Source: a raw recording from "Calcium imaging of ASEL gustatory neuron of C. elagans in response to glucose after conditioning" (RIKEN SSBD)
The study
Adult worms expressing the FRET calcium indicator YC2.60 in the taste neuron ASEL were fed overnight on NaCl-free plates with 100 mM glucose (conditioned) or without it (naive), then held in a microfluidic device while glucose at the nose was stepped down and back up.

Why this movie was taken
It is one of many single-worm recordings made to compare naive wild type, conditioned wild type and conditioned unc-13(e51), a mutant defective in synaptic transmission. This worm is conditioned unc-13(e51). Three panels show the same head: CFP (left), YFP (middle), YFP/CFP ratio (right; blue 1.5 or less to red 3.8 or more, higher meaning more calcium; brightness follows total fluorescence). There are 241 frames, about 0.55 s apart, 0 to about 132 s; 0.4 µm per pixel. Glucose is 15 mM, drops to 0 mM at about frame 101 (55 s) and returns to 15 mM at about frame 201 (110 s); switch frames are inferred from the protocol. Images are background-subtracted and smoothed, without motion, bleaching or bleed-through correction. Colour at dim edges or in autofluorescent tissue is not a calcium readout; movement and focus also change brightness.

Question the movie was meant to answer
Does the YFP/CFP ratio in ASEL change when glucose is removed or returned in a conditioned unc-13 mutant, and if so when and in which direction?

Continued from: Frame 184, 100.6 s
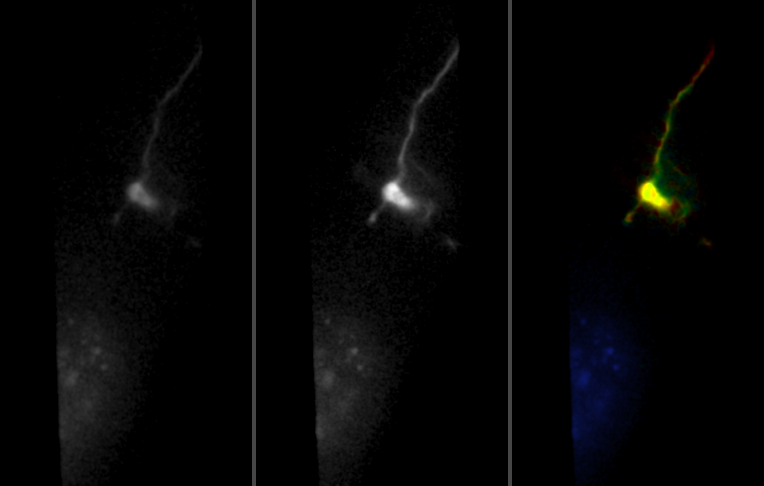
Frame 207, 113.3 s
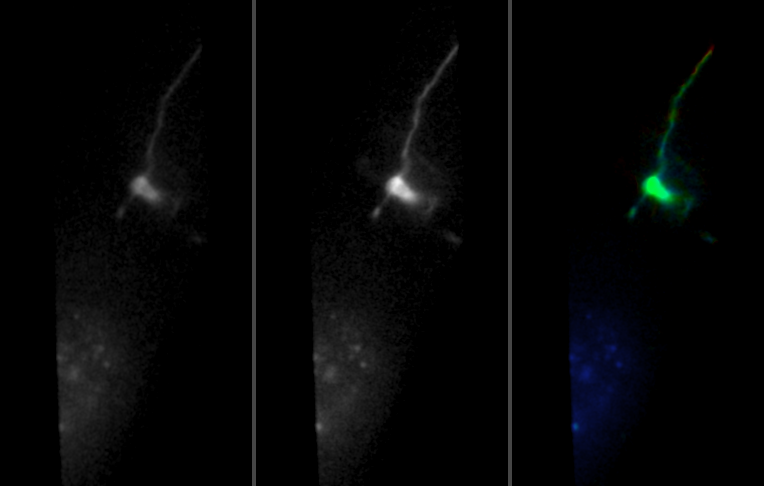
ASEL is now shutting off its calcium response close to the expected glucose return, in two stages. The soma's ratio holds steady near 3.3 from 102 to 107.3 s, then drops to about 2.8 by 109.5 s. It rebounds slightly, to 2.9 at 110.0–110.6 s, and from there falls continuously to about 2.5 at 113.3 s, far faster than the earlier adaptation. The short process and dendrite fall too, and CFP brightens as YFP dims, as expected when YC2.60 releases calcium. Pumps are probably clearing calcium as ciliary drive and channel entry decline.

The first drop begins between 107.3 and 108.4 s, before the inferred 110 s switch, whereas the sustained fall starts just after it. Either glucose returned slightly early, or the cell dipped on its own and the return then held it down; without a measured switch time, the cause is only probable.

The soma hardly moves during the first drop and shifts toward the nose mainly after 111.1 s, when much of the fall has already occurred, so movement is a poor explanation. If glucose did drive the fall, ASEL is excited by its removal and quieted by its return, without requiring normal UNC-13-dependent transmission.

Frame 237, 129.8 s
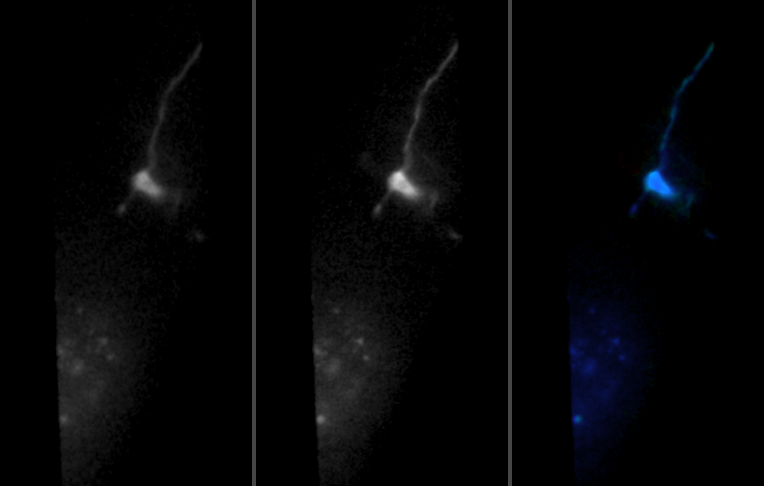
ASEL finishes clearing its calcium under what should be restored 15 mM glucose. The soma's ratio falls from about 2.5 to 2.1 by 118.8 s, then more slowly to roughly 1.75 by 129.8 s, with about half of this fall done in the first 5 s. This decelerating decay fits reduced calcium entry, with pumps and YC2.60's calcium release setting the tail. The short process and dendrite fall too. The distal dendrite keeps a higher ratio, as it did at rest, but relative to its own range it declines in step with the soma, so clearance shows no resolvable lag between compartments.

The final ratio is clearly below the lowest pre-removal value, about 1.96. Glucose return may suppress resting calcium entry. Bleaching is a weaker explanation, since the ratio showed no net fall during 55 s of constant glucose, but it cannot be excluded after the long exposure. Soma and gut granules creep toward the nose mainly after most of the fall, so movement does not explain the main recovery.

ASEL therefore rises around glucose removal and falls around its return despite unc-13 loss, favouring sensing within ASEL. Continuous recovery makes a chance decline less likely, but the switch timing, other switch cues and the role of conditioning remain untested here.

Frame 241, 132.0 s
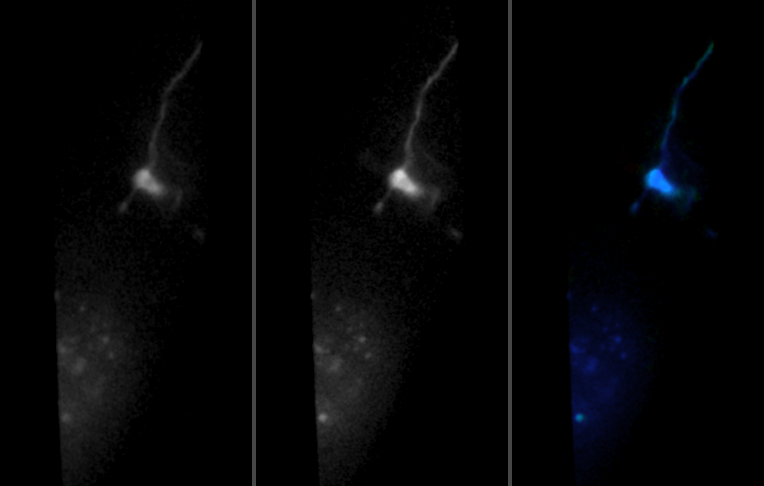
ASEL has settled into a low-calcium state in what should be restored 15 mM glucose. Its soma holds a ratio of about 1.75 from 129.8 to 132.0 s, with no further clear fall and no rebound, so calcium entry and removal now appear roughly balanced. Two seconds cannot rule out a very slow tail. The level is below the original 2, and since the ratio was stable through the first 55 s, a real undershoot is more likely than bleaching, though not proven. The short process goes from a lower to a higher ratio between neighbouring frames while the soma stays steady. This is probably noise in dim signal, so its low value at 129.8 s should not be read as local calcium clearance.

Soma and gut granules still creep together toward the nose, with no matching change in soma ratio.

In this conditioned unc-13 worm, then, ASEL calcium rises near glucose removal, partly adapts, and falls near glucose return. That favours sensing within ASEL. Two naive wild-type worms from the same dataset also show a large rise at the same point, so conditioning probably does not create the response; whether it alters its size or persistence needs more worms, and a switching control is needed for glucose specificity.

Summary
ASEL samples the world through a cilium at the nose, which lies outside the imaged area here. Ciliary depolarisation is known from other work on salt to raise calcium in the cell [PMC6401061], and YC2.60 reports this as a higher YFP/CFP ratio. In 15 mM glucose, ASEL rested at a soma ratio near 2.1, with small reversible wobbles between about 1.96 and 2.2 and no net drift. The visible head slid back and forth until about 18 s, up to 12 µm in one frame, without evoking a clear transient. At the inferred glucose removal the ratio lifted to 2.2 at 55.0 s and 2.8 at 55.6 s, reached 3.5 by 57.2 s and peaked near 3.8 at 60.0 s, while CFP fell and YFP rose. It declined to about 3.3 by 72 s, recovered slightly, eased to 3.2 by 86–88 s and then fluctuated between 3.2 and 3.4 until 107 s, so ASEL stayed active throughout glucose absence, probably with partial adaptation. It dropped to 2.8 between 107.8 and 109.5 s, rebounded briefly to 2.9, then fell continuously from 110.6 s to 2.5 at 113.3 s, 2.1 at 118.8 s and about 1.75 by 129.8–132.0 s, probably as calcium entry declined and pumps cleared the cell.

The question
Yes: in this conditioned unc-13 worm, ASEL's ratio rises at glucose removal (55.0–57.2 s), stays high, and falls near glucose return (107.8–118.8 s). The direction is clear, because CFP and YFP change oppositely and neither movement nor bleaching explains the pattern. Timing is answered better for removal than for return. Five other recordings from the dataset also rise at the same frame or the next, which supports the inferred removal time. The fall here begins about 2 s before the nominal 110 s, with its sustained part just after; some other worms also start falling early, so a spontaneous decline may add to the effect of glucose. The response's survival, seen in two further unc-13 worms too, suggests that normal UNC-13-dependent transmission is not required and favours sensing within ASEL, but neuropeptides, gap junctions, and flow or osmotic cues remain possible. Two naive wild-type worms respond to removal as strongly, so conditioning probably does not create the response.

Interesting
1. ASEL adapts only partly here, keeping about 70% of its peak rise late in glucose absence. Three other conditioned worms, two of them unc-13, keep 75–80%, but two naive wild-type worms keep only about 35–50%. Conditioning might make the response more sustained, without needing UNC-13. Confidence is low, with so few worms, unsteady baselines in some and a high-affinity indicator. Test across all recordings, with longer removals, graded steps and a lower-affinity indicator.

2. Large head displacements before 18 s evoke no clear soma transient, beyond a rise of a few per cent near 14.8 s, suggesting that ASEL is insensitive to this deformation. The front of the head mostly slides as one piece, while the neck is compressed at 7.7 s and then re-extends. Residual muscle activity, despite unc-13 loss, may cause some of the movement. I am fairly confident of the missing response, less of the movement's cause. Test with pressure steps at constant glucose, and with muscle imaging or paralysis.

3. The final ratio, about 1.75, lies below every pre-removal value, and the five other worms also end below their level just before removal. Glucose return might suppress resting calcium entry. Confidence is low to moderate: the steady first 55 s argues against simple bleaching in this worm, but cumulative bleaching is not excluded. Test with constant-glucose bleaching controls and repeated steps.

